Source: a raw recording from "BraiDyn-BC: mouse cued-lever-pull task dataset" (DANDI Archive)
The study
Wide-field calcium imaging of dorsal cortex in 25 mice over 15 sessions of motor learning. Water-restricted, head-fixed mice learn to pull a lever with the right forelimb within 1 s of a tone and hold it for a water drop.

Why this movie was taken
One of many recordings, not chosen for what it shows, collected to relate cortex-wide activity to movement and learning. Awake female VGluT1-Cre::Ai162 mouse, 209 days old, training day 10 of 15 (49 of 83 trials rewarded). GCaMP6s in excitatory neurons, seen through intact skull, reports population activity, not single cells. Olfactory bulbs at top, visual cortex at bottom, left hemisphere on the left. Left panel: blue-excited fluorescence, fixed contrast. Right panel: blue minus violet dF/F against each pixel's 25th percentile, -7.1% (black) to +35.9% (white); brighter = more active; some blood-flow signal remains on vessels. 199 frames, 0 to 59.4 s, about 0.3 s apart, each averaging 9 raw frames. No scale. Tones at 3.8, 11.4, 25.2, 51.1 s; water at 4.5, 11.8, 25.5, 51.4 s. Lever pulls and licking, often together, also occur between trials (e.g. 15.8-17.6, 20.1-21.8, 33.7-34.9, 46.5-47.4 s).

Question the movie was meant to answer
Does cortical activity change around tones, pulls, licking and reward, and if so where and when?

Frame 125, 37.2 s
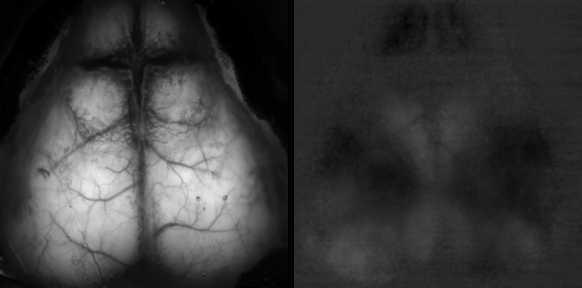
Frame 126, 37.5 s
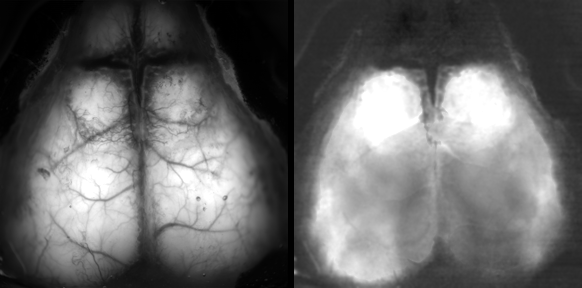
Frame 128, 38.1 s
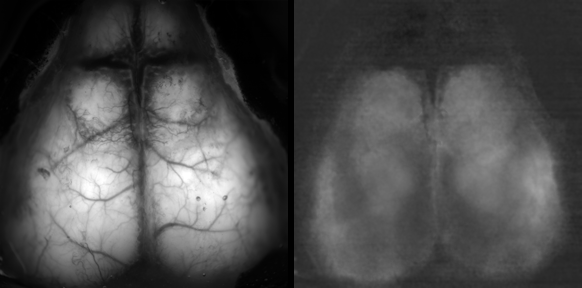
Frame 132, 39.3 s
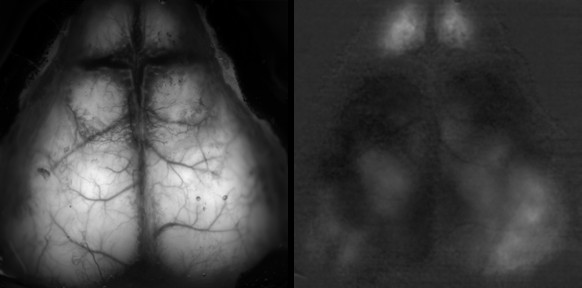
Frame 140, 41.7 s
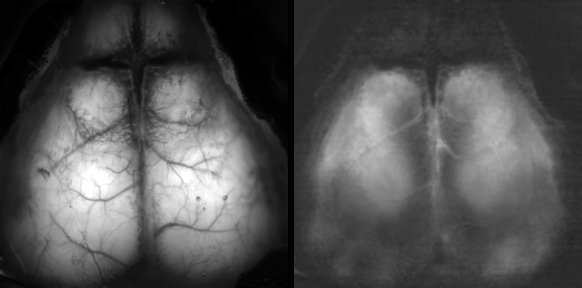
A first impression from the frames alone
Giant near-synchronous frontal burst at one uncued pull, far stronger than at other pulls. Frames: within one 0.3 s step (37.2 to 37.5 s) both frontal territories go from near baseline to the clipped top of the dF/F scale, and by 38.1 s they are back near 10%. Other pulls, rewarded or not, give several-fold smaller and longer frontal activity. Knowledge: some GCaMP6 mouse lines show brief interictal-like cortical flashes, and startle or vigorous movement can also recruit frontal cortex. Inference: an all-or-none, hypersynchronous event may coincide with or trigger the pull, rather than ordinary graded motor drive. The recorded pull starts in the same frame, so order is unresolved.

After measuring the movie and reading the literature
Brief giant cortical flashes, often at lever pulls
In one mouse filmed on three training days, the front of the cortex flashed 15 times in three minutes, more strongly and briefly than at its other pulls; 12 flashes came at the start of a lever pull and 3 came with no pull or lick, which resembles the seizure-like flashes known from other calcium-sensor mice but is not proven to be that.

No LFP, raw 30 Hz frames or pull force are available, so cause and order stay open; what follows is what the pixels support.

The burst is real. Between 37.2 and 37.5 s both frontal territories jump from about 1% to at least 35% dF/F and fall to 11% within 0.6 s, with lateral margins and left visual cortex recruited. The unclipped blue panel shows the same jump with little violet change, no shift and no olfactory bulb response. Averaging over 0.3 s cannot create such a peak, but hides its true width.

It is not unique and not tied to one pull: a second burst at 44.7 s comes with no recorded pull or lick. Mouse #125 shows 15 in three one-minute clips (2, 10 and 3), mostly bilateral and frontal-lateral. Mouse #130 shows three smaller ones, all at pulls, and these I do not count as secure. Awake #116 and anaesthetised #127 show none.

Is this a separate class? Among frontal peaks narrower than 0.9 s, 18 lie at or below 10.8% and 18 at or above 23.4%, none between, and the gap survives cuts of 0.7 and 0.8 s. But amplitude alone is continuous, the gap fills when the width cut is lengthened to 1.0 s or more, wide peaks outside the frontal ROI are as large as many of the narrow ones, and 0.6 s rebinning blurs the distinction. The class is supported, not proven.

Behaviour cuts both ways. 15 of 18 events fall within 0.4 s of a pull onset against 4.1 by chance, yet 3 occur without pull or lick and 53 of 68 pull onsets have no event. Body load is low around events in the main clip and #130, but not on days 3 and 5, so it does not exclude a movement-related volley.

The nearest opened paper, Steinmetz 2017 (PMC5604087), describes brief, large, mainly anterolateral flashes matched to interictal-like LFP events in other GCaMP6 lines, without obvious behaviour. I put the same kind of event in #125 at about 60% and a physiological pull volley at about 30%. What is left as new is one VGluT1-Cre::Ai162 mouse and the coincidence with pull onset; that the events cause pulls is speculation (20%). The dataset paper states that its animals lack such activity, with a supplementary figure I could not see. A prominence-width screen of #125's full sessions at 30 Hz, with lever and paw traces, is the next step.

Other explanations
1) Physiological movement or pull-initiation volley, about 30%; the best reading for mouse #130. For: 15 of 18 events within 0.4 s of a pull onset against 4.1 expected by circular shift (none of 3000 shuffles as high); per clip p <0.0002 (day 3), 0.015 (day 5), 0.001 (#130), 0.40 (main). Two further clips' first frames (day 3, #130) start at a decaying 28% beside a pull at 0.0-0.1 s; not counted. Against: 3 of 18 without pull or lick; 53 of 68 pull onsets have no such event, including short ones. Body load: pooled p = 0.024 comes from the main clip (p = 0.031) and #130 (p = 0.015) only; day 3 p = 0.59 and day 5 p = 0.84 show no difference. Thus load, known only as 2 s means, does not exclude this rival.
2) Arousal, startle or state transition, about 8%. Pupil and face video exist but are not available here; untested.
3) Artefact, about 2%: no shift, no duplicates, olfactory bulb flat, small violet change, seen in the unnormalised panel.
4) A unique event tied to one pull: rejected.

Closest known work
PMC5604087 (Steinmetz 2017; opened), the nearest. Same: large (>10% dF/F), brief, nearly always bilateral events, largest in fronto-motor-somatosensory cortex, usually weaker in visual cortex, a separate prominence-width cluster, matched there to LFP. Differs: mostly Emx1-Cre;tTA;Ai93; Slc17a7-Cre;Camk2a-tTA;Ai93 1/5 mice; one Ai94 (GCaMP6s) case; Ai162 not in its incidence table; 'no obvious behavioral manifestations'. Left as new: candidate events in one Slc17a7(VGluT1)-Cre::Ai162 mouse, and their coincidence with pull onsets.
PMC12307678 (opened): same dataset, states absence.
PMC6086366 (Daigle 2018, cited by the source): could not be opened; may already describe Ai162 events.
PMC5550430 (abstract only): drug-induced interictal events in V1; different cause and place.
PMC9671502 (abstract only): self-initiated lever-pull wide-field imaging, activity over seconds before pulls.

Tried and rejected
Motion, duplicate frames and violet jump as causes. Event tied to one pull. My own earlier claim that low body load argues against movement in general: withdrawn, it fails in 2 of 4 clips. Frontal maximum against 2 s load: r = -0.16 to 0.20, too coarse to exclude graded drive; pull force is not available. Sub-frame onset fit cannot order burst and pull; decay constant often at its bound. First fit script failed on a binning bug. Averaging and excerpting: 0.3 s averaging lowers and widens brief peaks and cannot create them, but it hides true width and order and makes the 0.9 s cut coarse (about three bins); rebinning to 0.6 s blurs the class. Each clip is about 1 of 30 min, so rates per session are unknown. Baseline is per clip, so amplitudes between clips and mice are not strictly comparable. Ten searches found nothing closer.

